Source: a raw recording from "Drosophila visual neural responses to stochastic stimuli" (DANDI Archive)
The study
The authors alter ion channel expression in single cell types of the fly's motion-detection circuit and image the direction-selective T4 (light edges) and T5 (dark edges) neurons, to ask how the timing of their inputs sets the speed tuning of motion detection.

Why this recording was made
It belongs to the group with RNAi against the calcium channel cacophony in the amacrine cell CT1, an inhibitory input to T4 (T4T5_GC6f_CT1_CacRNAi; living female). T4 and T5 in the optic lobe carry GCaMP6f, brighter when calcium rises, imaged by two-photon (930 nm). Left panel: fluorescence, fixed contrast. Right panel: dF/F against each pixel's 25th percentile in the clip, black -46.2% to white +486.3%. The clip covers 0 to 59.69 s: raw frames 1-780 of 12762, four averaged per frame, about 0.31 s apart (13 Hz assumed; the file also says 3 Hz). Visual stimuli were used, but which and when is not stored. Frames appear already motion-corrected; black margins and jumps can remain, and 3 raw frames were moved back. Smoothing 1 px; bleaching uncorrected; scale and orientation unknown. Horizontal stripes or uniform flicker are probably stray stimulus light. No structures are labelled.

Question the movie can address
Does T4/T5 fluorescence change during this minute, and if so where, when and for how long?

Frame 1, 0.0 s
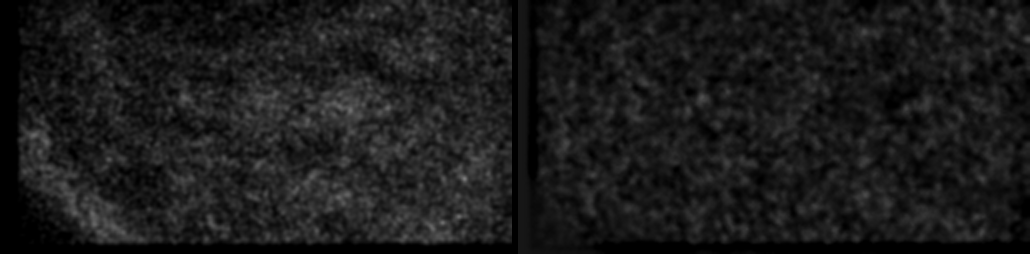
T4 and T5 neurons are at rest or only weakly active as the clip opens: GCaMP6f fluorescence is dim, and dF/F shows only fine speckle with no patch or layer standing out, as expected from photon noise at low signal. The faint, broad glow is probably neuropil packed with T4/T5 processes. A brighter curved band at one edge could be another layer or neuropil of these cells, or simply denser labelling, since steady brightness also reflects how much indicator is present.

From other work, T4 dendrites in medulla layer 10 compare light-edge signals from neighbouring points of the eye, and T5 dendrites in lobula layer 1 do the same for dark edges. Differently timed excitation and inhibition make each cell prefer one direction, and its axon carries that signal to one of four lobula plate layers.

CT1, a wide-field GABAergic amacrine cell, supplies inhibition in each column through terminals that act largely independently. RNAi against cacophony, the main presynaptic calcium channel in flies, should reduce calcium entry there and probably weaken or retime GABA release. The experiment asks whether this shifts T4/T5 speed tuning; this clip, without stimulus times or a control, can show only when and where calcium rises.

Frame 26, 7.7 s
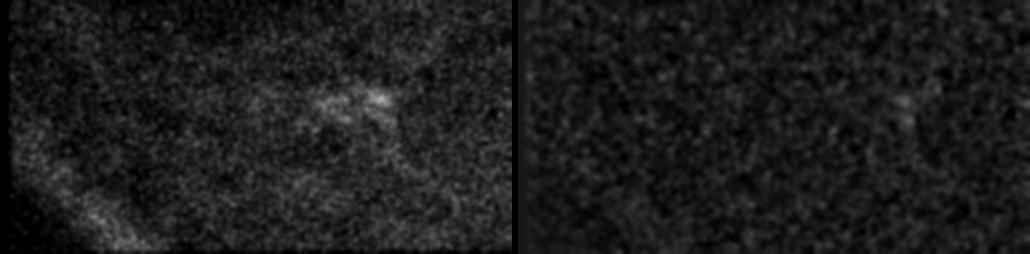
One small group of T4/T5 processes near the centre of the field brightens, while the rest of the labelled neuropil stays at rest. By 2.5 s a compact cluster has emerged from the diffuse glow: the half farther from the edge band gains nearly half its starting signal and the nearer half about a fifth, while tissue away from the cluster does not change. dF/F hides most of this, because the cluster starts near or below its reference level. The gain takes about 2 s and then levels off, which could be resting calcium settling at a higher level or a slight change in depth as the image steadied.

The far end also shows a faint dF/F spot at 5.2 s, absent at 6.5 s and somewhat stronger at 7.7 s, with a weak trail that could be a neurite. A rise confined to a few processes would fit T4/T5 cells, each of which views a small patch of the visual world. Because the spot lies on the edge of a bright structure, residual movement could also produce it. Nothing here can be attributed to a stimulus or to CT1.

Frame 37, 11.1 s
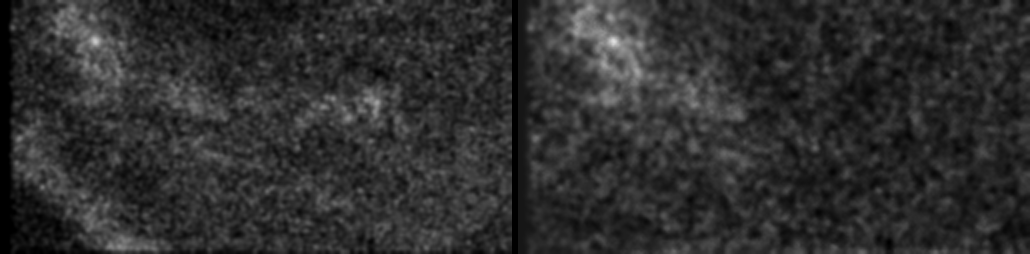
A population of T4/T5 processes has abruptly raised its calcium, the first strong response of the clip. At 10.5 s the responding tissue is still at baseline; at 10.8 s a patch beyond the curved edge band has more than doubled its signal, and by 11.1 s it is brighter still, with a weaker streak running toward the central cluster. The cluster shows no matching rise, so the activation is regional. The edge band had already risen by about a third at 9.2 s, so its processes were probably engaged first.

From about 8 s the whole image also gains an even background, and it rises just as much in the corner that contains no tissue. That part is not calcium; it is probably light from the stimulus display reaching the detector, which would mean the fly's view is getting brighter. A light edge spreading across the display would produce both this slow ramp and a sudden local response, and would make T4 the likelier source. An onset within a few tenths of a second suits calcium entering many neighbouring cells together. Tissue movement is less likely because the cluster and band stay in place.

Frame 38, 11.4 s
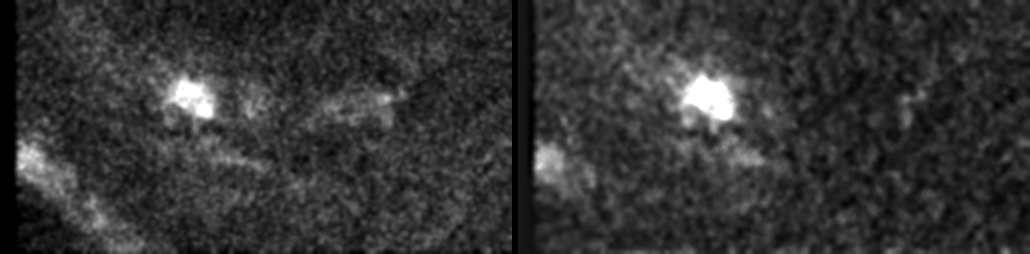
Calcium has moved from the broad patch seen at 11.1 s to a compact group of T4/T5 processes nearer the central cluster. Within about 0.3 s the patch has lost roughly half of its rise, while dF/F in this group saturates where only the faint streak lay. Small prongs at its border look like neurites or neighbouring terminals. The stretch of the edge band nearest the patch also brightens strongly, as does a thin process lying between this group and the band.

A moving edge would cause such a handover, because neighbouring columns view neighbouring points and T4/T5 cells are driven in sequence. GCaMP6f falls quickly in the first patch, but a drop by half in 0.3 s is plausible once calcium entry stops. The tissue has moved sideways only slightly, by much less than the distance between the two sites, so the relocation is not a displaced image; a small depth change could still alter how bright each site looks. The simultaneous brightening of the group, the thin process and the band suggests that several compartments or layers of T4/T5 cells respond together.

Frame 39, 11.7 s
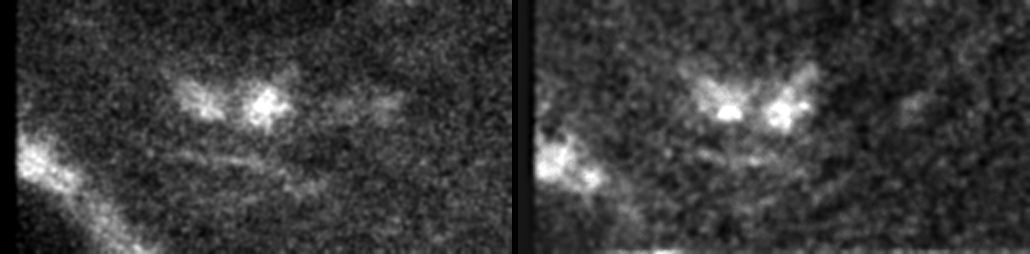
Activity is passing from one small group of T4/T5 processes to the next. The group that saturated at 11.4 s stays in place but fades, keeping high dF/F mainly on the side facing the central cluster. Between it and the cluster, a second compact group has risen strongly from a faint haze, with short branch-like extensions. With the patch at 11.1 s, this makes three steps in one direction, as expected if a moving edge crosses neighbouring points of the eye and drives the cells viewing them in turn.

The first group falls smoothly in place, which is how GCaMP6f should behave after a brief calcium entry. The tissue has shifted sideways a little more in this frame, yet still by only a small fraction of the distance between the groups, so the step belongs to the cells. The edge band brightens further, to about five times its resting signal at the end that responded first, and the thin processes stay active, so a second region is taking part at the same time. No effect of CT1 can be inferred.

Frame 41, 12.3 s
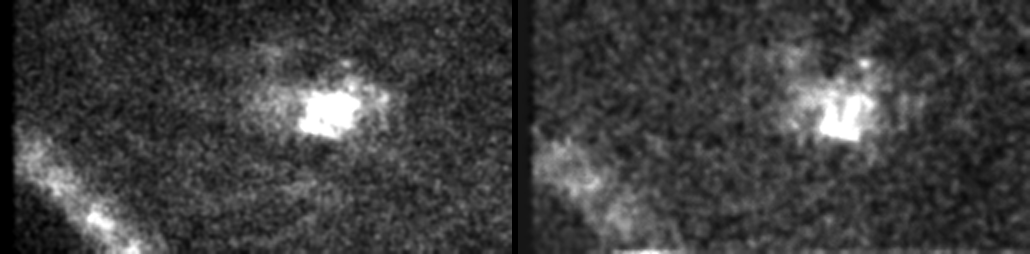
Calcium activity has taken another step in the same direction, now reaching T4/T5 processes at the near end of the central cluster. The second group stays active at 12.0 s, resolving into several separate spots that are probably individual dendrites or terminals, with one more spot ahead of it. By 12.3 s that group has faded to haze, and the processes ahead of it are saturated, the strongest response so far. The first group had already faded.

This orderly advance, each site active for a few tenths of a second, best fits an edge crossing neighbouring points of the eye. The edge band carries its own sequence: the end that brightened first is dimming while the stretch farther along reaches its peak, about three times its resting signal. The thin processes between band and cluster also light up in turn, their near parts at 11.4 to 11.7 s and a strand farther along at 12.0 s, so their apparent change of position is activity travelling through them. They may be axons linking two layers of the same cells.

The newest patch has oddly straight borders, a sign of small movement during the scan, so its shape should not be over-read.

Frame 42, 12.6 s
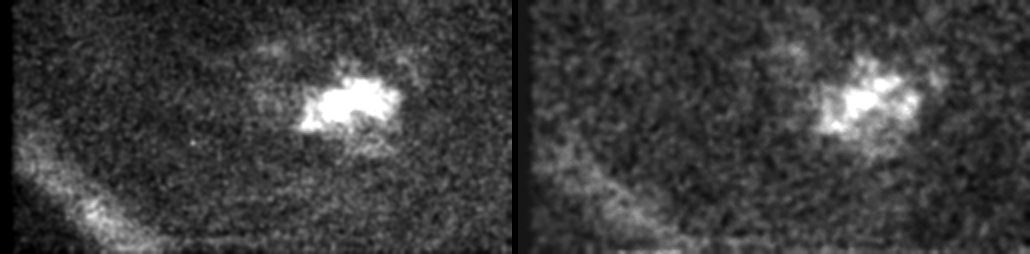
Calcium activity has now moved into the central cluster, so the T4/T5 processes that glowed steadily earlier can respond too. The near end, saturated at 12.3 s, has fallen to a moderate level with one bright spot left. The strongest dF/F now lies in the middle of the cluster, with separate spots reaching its far end, probably individual dendrites or terminals. GCaMP6f fluorescence is bright along the whole cluster, but its high baseline keeps dF/F lower than in the dimmer tissue activated before it, so the smaller dF/F need not mean less calcium entry.

This is a further step in the same direction, still consistent with an edge driving neighbouring columns in turn. The straight borders vanished within one frame, so they probably came from movement rather than anatomy, and a small displacement of this bright cluster could add to the dF/F change. The edge band is fading too: the end that responded first is down to about twice its resting signal, while the stretch that responded later is still higher than that. The band's sequence is therefore ending in the order in which it began.

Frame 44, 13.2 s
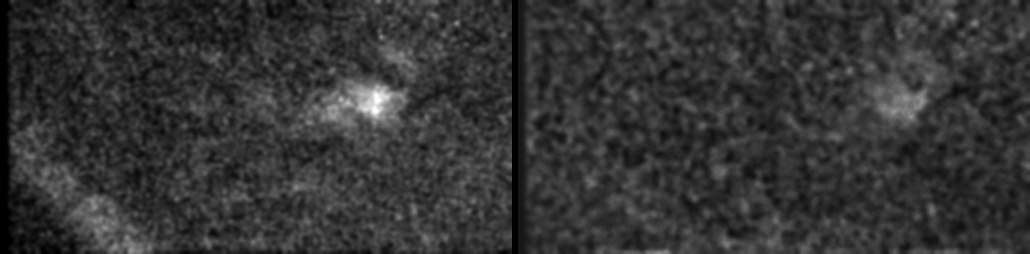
T4/T5 calcium is now falling back toward rest, and the activity ends without a strong response beyond the central cluster. The cluster's near end clears first. By 12.9 s the remaining dF/F lies in its middle and far parts, with a weaker spot just past the far end, and by 13.2 s only a faint haze is left at that end. The processes driven last therefore recover last, which fits the earlier sequence and suggests each group's calcium is cleared or buffered soon after its drive stops. From first patch to near-baseline, the episode lasts about 2 s on the assumed clock.

The advance may stop because the edge left the area these cells view, the stimulus ended, or the active layer leaves the imaging plane. Fine spots blurring into haze could reflect a depth shift as well as decay. The edge band has lost its dF/F but keeps its dim glow, so that glow is mostly resting indicator.

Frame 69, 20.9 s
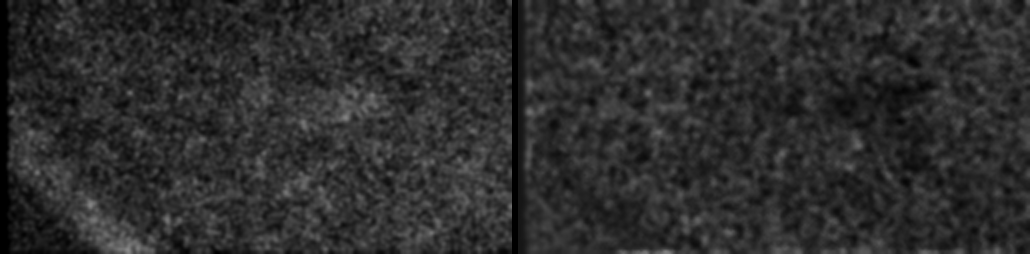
T4/T5 calcium completes its return to rest and no second response follows through 20.9 s. The fall has two phases: the far end of the central cluster loses most of its remaining response by about 14.5 s, then sinks more slowly until about 20 s, leaving only a diffuse glow. The fast phase fits calcium clearance and indicator unbinding once the drive stops.

The even background light that rose during the response has now levelled off and stays high. Because it adds equally everywhere, it lifts dF/F more in dim tissue than in the bright cluster and exaggerates the dark dF/F patch there. The dip is still real: with that light removed, the cluster's far half falls about 30% below its level before the response, and the nearer half about 10%. Surrounding tissue and the edge band hold nearly the same fine structure and brightness, which argues against bleaching or a large focus change. Resting calcium in these processes may be lower while the fly's view is bright, through inhibition or the loss of a tonic drive, although a small depth shift cannot be ruled out.

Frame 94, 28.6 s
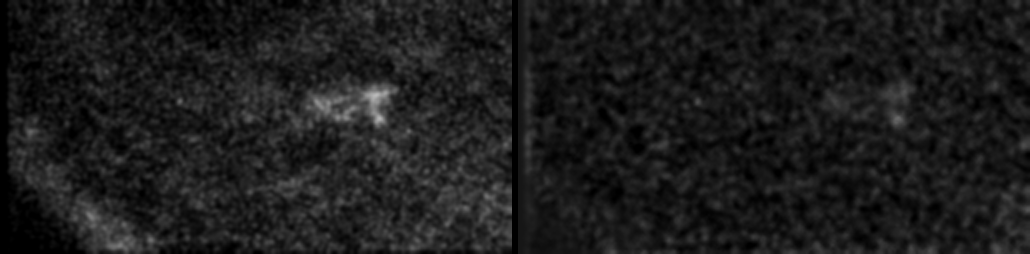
A second wave of calcium has crossed the T4/T5 processes, weaker than the first but along the same path and in the same direction. A faint rise appears near the start of the first sweep at 23.4 s, moves to the group beside the central cluster by 23.7 s, peaks at the cluster's near end at 24.0 to 24.3 s and at its far end, with two neighbouring spots beyond it, at 24.6 s. It is over by about 25.5 s. The near end rises only about a quarter as much as in the first response, while the spots beyond the cluster respond about as strongly as before.

The even background light falls from about 21 to 25.5 s, so the fly's view is probably darkening. A dark edge moving the same way as the earlier light edge would explain the repeated path, and would make T5 the likelier source. T4 and T5 axons that share a preferred direction end in the same lobula plate layer (PMC5582866), so this row of processes could be one such layer. The edge band barely responds.

Afterwards the cluster's far half stays brighter than before the first response, sharply branched in some frames. Residual movement blurs its shape, but resting calcium may have risen with the darker view.

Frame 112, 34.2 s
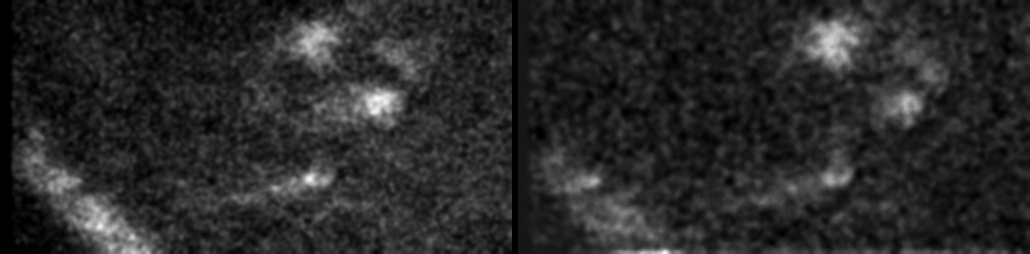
T4/T5 processes have entered a third response, the most widespread so far. Through 32.3 s they stay near rest, apart from the cluster's steady glow. The edge band begins to brighten by 33.2 s. At 33.8 s the cluster's far end, an arc beyond it and a thin process between cluster and band rise together, and by 34.2 s a compact patch beside the cluster joins them. The thin process ends in a bright tip, probably a neurite with its terminal or dendrite.

The even background light starts to rise again at about 33 s, as it did around the first response, so a light edge is probably entering the view once more and T4 cells are likely to be active. This time activity starts near the cluster's far end, where the first two sweeps finished, so the edge may come from the other side.

The band responds in this response and the first but hardly in the second, when the light was falling. That preference would fit a layer of T4 dendrites, with the thin processes as axons leading toward the lobula plate, though nothing here labels them. Some dF/F along the image border comes from residual tissue shift.

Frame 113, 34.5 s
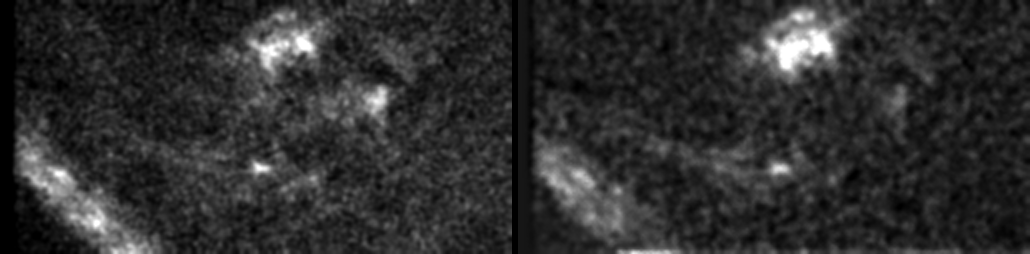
T4/T5 activity is passing to neighbouring processes, and two separate structures now shift together. Beside the central cluster, the active patch advances away from the cluster's far end, toward the edge-band side, and strengthens from moderate to saturated dF/F across two main lobes, probably neighbouring dendrites or terminals. The thin process's bright spot reappears farther along in the same general direction. The cluster's far end and the arc beyond it lose most of their dF/F, while the edge band's becomes stronger.

The cluster's bright end and the band stay nearly in place, so a simple sideways tissue shift does not explain these displacements; depth movement could still alter shape and amplitude. Parallel retinotopic layers following one moving edge would fit, and the progression runs roughly opposite to the first sweep, although its direction in visual space is unknown. The relocated spot weakens my reading of a fixed neurite tip at 34.2 s: the process may be a thin layer along which activity travels.

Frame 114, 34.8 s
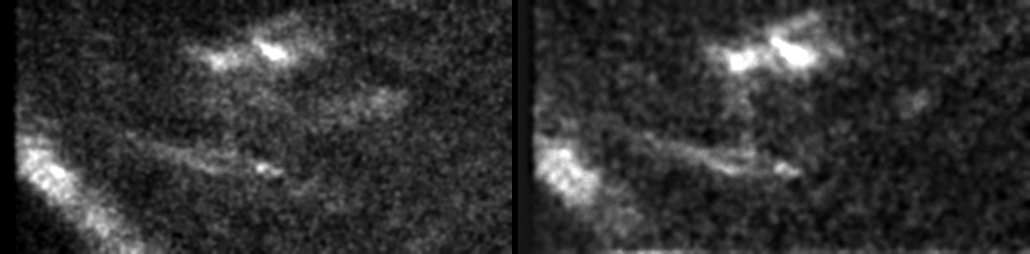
T4/T5 activity takes another step toward the edge-band side, now in three separate structures at once. Beside the central cluster, the lobe nearest it fades while a compact group ahead, only haze at 34.5 s, rises to saturated dF/F; a second group remains saturated between them. These discrete groups are probably neighbouring dendrites or terminals driven in turn.

The thin process now brightens along much of its length ahead of its bright spot, which hardly moves. This supports a thin layer of active processes, or a neurite filling with calcium, more than one travelling spot. In the edge band, dF/F falls along the stretch active before and concentrates near one end.

Matching progressions suggest that several retinotopic layers follow the same stimulus, probably a moving edge. The cluster's remaining dF/F is weak and its shape has blurred, so depth movement may still alter these shapes, but it would not easily produce this ordered, parallel redistribution.

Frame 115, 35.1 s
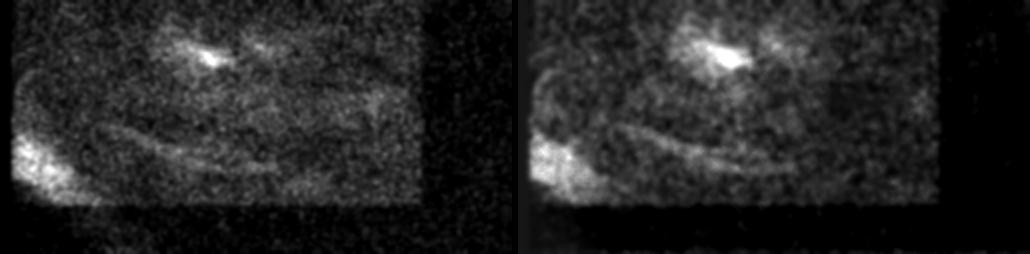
T4/T5 activity narrows to the leading part of the patch, continuing toward the edge-band side. Next to the former lead group, the lobe saturated at 34.8 s is reduced to weak haze, while the group ahead gets stronger and diffuse signal spreads around and beyond it. The thin process loses its bright spot, but activity along it has moved too: its leading part now peaks while its trailing part is already falling. The edge band keeps high dF/F at its visible end. This is a further handover between neighbouring columns, with calcium falling behind it.

Wide empty margins show a large brain movement in this frame, which the alignment had to undo. The tissue that remains visible lines up with the neighbouring frames to within a small fraction of the distance between lobes, so the surviving lobe is not the vanished one displaced. Brightness is less certain, because movement during the scan can blur or dim structures. Dark margins contain no tissue data and do not show silent cells.

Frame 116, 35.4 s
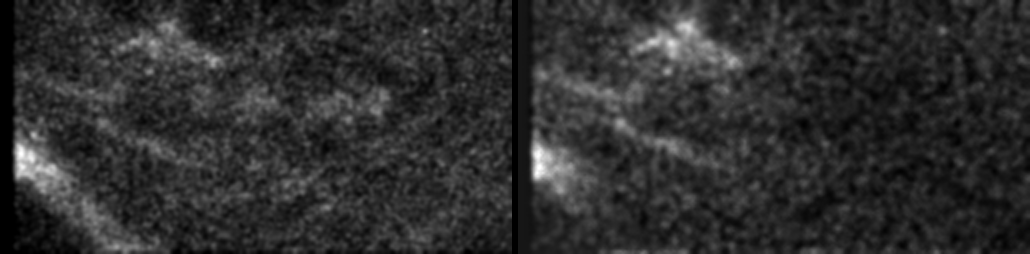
T4/T5 activity makes one more step toward the edge-band side, but more weakly. The lobe that was saturated at 35.1 s falls to a small residual spot in nearly the same place, while the processes just ahead of it, diffuse haze before, now carry the strongest dF/F in this group as a branched, spotty patch. The edge band's dF/F contracts further toward its end at the image border, although its resting glow extends well beyond. The thin process stays active nearer that border and fades along its trailing part, and a second faint strand appears beside it, perhaps another process or layer.

The wide margins have gone, and the residual lobe, the thin process and the band keep their positions, so the sequence of handovers continues across the frame with the large movement. The weaker peak could mean that the edge is leaving the area these cells view, or that depth has changed. The central cluster remains faintly labelled without clear dF/F. With the even background light removed, its far half is now dimmer than before this response began, so its cells have returned to rest or slightly below it.

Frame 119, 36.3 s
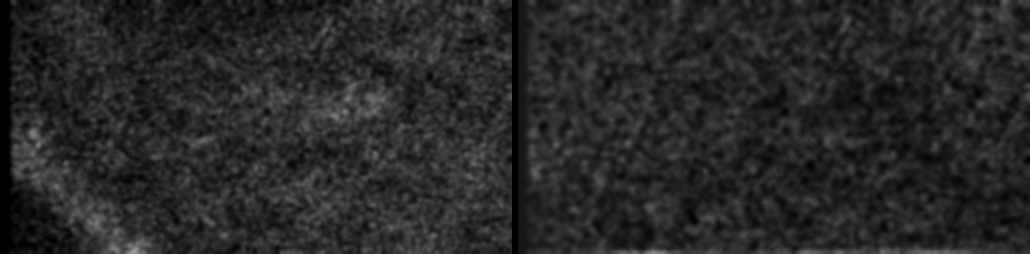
T4/T5 calcium falls back to rest in all the active structures within about a second, ending the third response. The branched patch drops to weak haze by 35.7 s, with a fainter haze just ahead of it, and the thin process nearly vanishes. The second strand, nearer the image border, keeps modest dF/F, as does the end of the edge band. By 36.0 s only traces remain there and in the corner ahead of the patch; by 36.3 s dF/F is uniform speckle.

Because the last signal lies on the leading side in each structure, the activity probably ran out of the imaged area, as it would if an edge moved on to columns outside the field, though a stimulus ending could look similar. Loss of focus alone is less likely, since the edge band and central cluster keep their dim resting glow. The response lasted about 3 s on the assumed clock. The fall is quick for GCaMP6f, but less so if the true frame rate is nearer 3 Hz.

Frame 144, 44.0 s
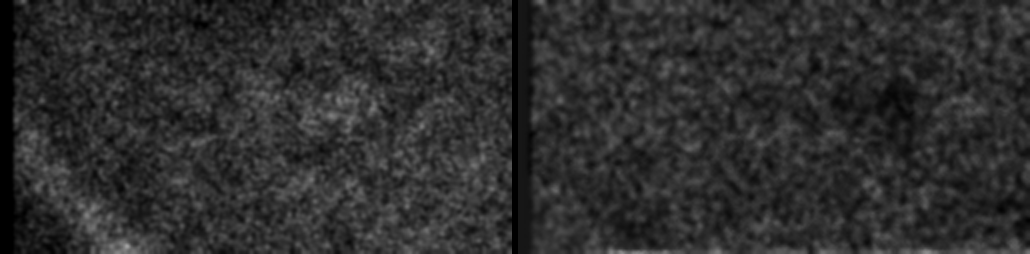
T4/T5 neurons stay at rest for these roughly 8 s, with no further response. The quiet gap fits discrete episodes set by the stimulus rather than continuous spontaneous activity: the even background light levels off by about 38 s and then stays high, as it did after the first response, so the fly probably faces an unchanging bright view.

The sustained change is in the central cluster, whose compact glow becomes diffuse and whose dF/F turns dark from about 38.8 s. The extra light exaggerates this dip, because it lifts dF/F less in bright tissue than in dim tissue. The dip is nevertheless real: with the light removed, the far half carries only about half the signal it had at 26 to 32 s, and the nearer half about 70%, while surrounding tissue and the edge band change little in brightness or fine structure.

This is the second time the cluster is dim when the view is probably bright, and it glowed more when the view was dark. Resting calcium in these processes may therefore follow light level, through tonic input in the dark or inhibition in the light. A small depth change could contribute.

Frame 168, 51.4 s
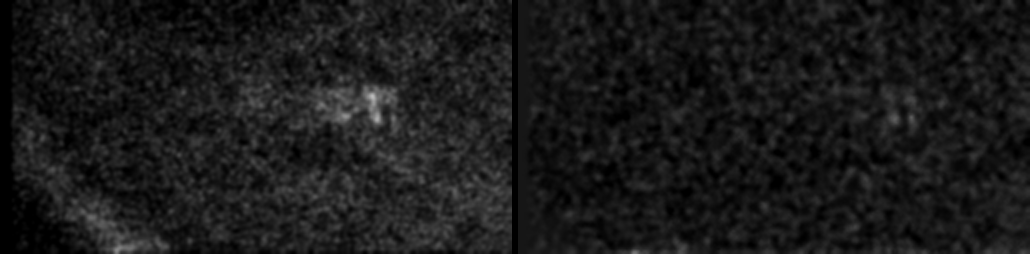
A fourth calcium response crosses T4/T5 processes in this interval, weak and brief. A faint patch appears beside the central cluster at 46.8 s, in the tissue that carried the third response. At 47.1 s it is clearest on the side nearer the cluster's far end, with a thin streak and a spot near the cluster's other end. At 47.4 s the peak has moved to the next lobe toward the edge band, and by 48.0 s it is gone. It advances in the same direction as the third response with roughly a fifth of its amplitude. The band hardly joins in.

The even background light falls from about 45.5 to 50 s, so a dark edge is the likely drive and T5 the likelier source. The third and fourth responses would then be a light and a dark edge moving the same way through one layer, as the first and second were in the cluster's row.

As the light falls, the cluster regains its bright, branched look; from 48.9 s its far end shows weak dF/F that resolves into spots. Its far half recovers most of its earlier signal over about 3 s. Calcium rising with the darker view would explain this better than depth drift alone, though the changing spots show some movement.

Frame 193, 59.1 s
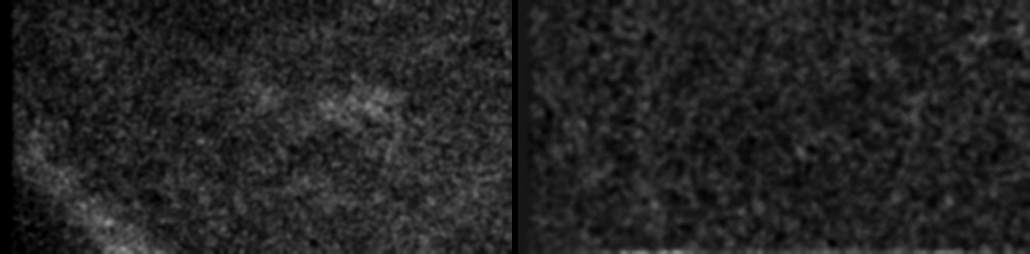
T4/T5 neurons show no further discrete response up to 59.1 s. The weak dF/F at the far end of the central cluster fades by 53.8 s and returns only faintly at 55.4 and 56.6 s, while its branches sharpen and blur with small movements. From about 57 s the cluster begins to lose signal, giving way to a more diffuse glow by 59.1 s.

Over the same 2 s the whole field brightens evenly, and the corner without tissue brightens as much as the neuropil, so this is added light rather than calcium; a bright stimulus is probably spreading over the display again. The cluster's dimming matches its behaviour in the earlier bright periods. The edge band also rises slightly at about 58 to 59 s, as it did shortly before the first and third responses. The return of brightness makes bleaching an unlikely cause of the earlier dimming.

Over the minute so far, T4/T5 calcium rose in four brief episodes, near 11, 24, 34 and 47 s, each advancing across neighbouring sites. Two came with rising and two with falling background light, so they are very probably driven by light and dark moving edges. Any CT1 effect remains untested.

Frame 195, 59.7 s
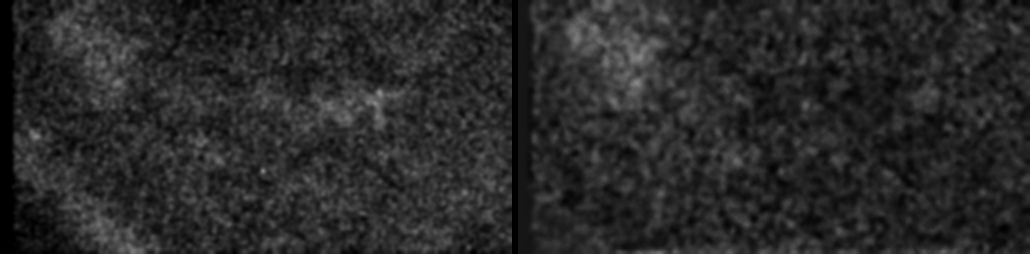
A fifth T4/T5 response is beginning just as the clip ends. Processes on the edge-band side of the field, set off from both the band and the central cluster, begin to brighten at 59.4 s as a faint oblique patch. By 59.7 s the GCaMP6f signal there is about twice its resting level and dF/F has risen over a broader, mottled area, while the band shows no matching rise. The cluster looks more branched than at 59.1 s, but without clear dF/F.

This is the same site where the first sweep began, and it activates at the same stage of a rising, even background light. The simplest reading is that the same light edge has returned and that T4 cells viewing this part of the eye are starting to respond again. A rise that builds in one place over two successive frames supports calcium entry; even stray light would not make a patch, and the band staying in place argues against a sideways shift. The rise is still weak beside the saturated responses, and the clip stops before any advance or decay could confirm that the sweep repeats.

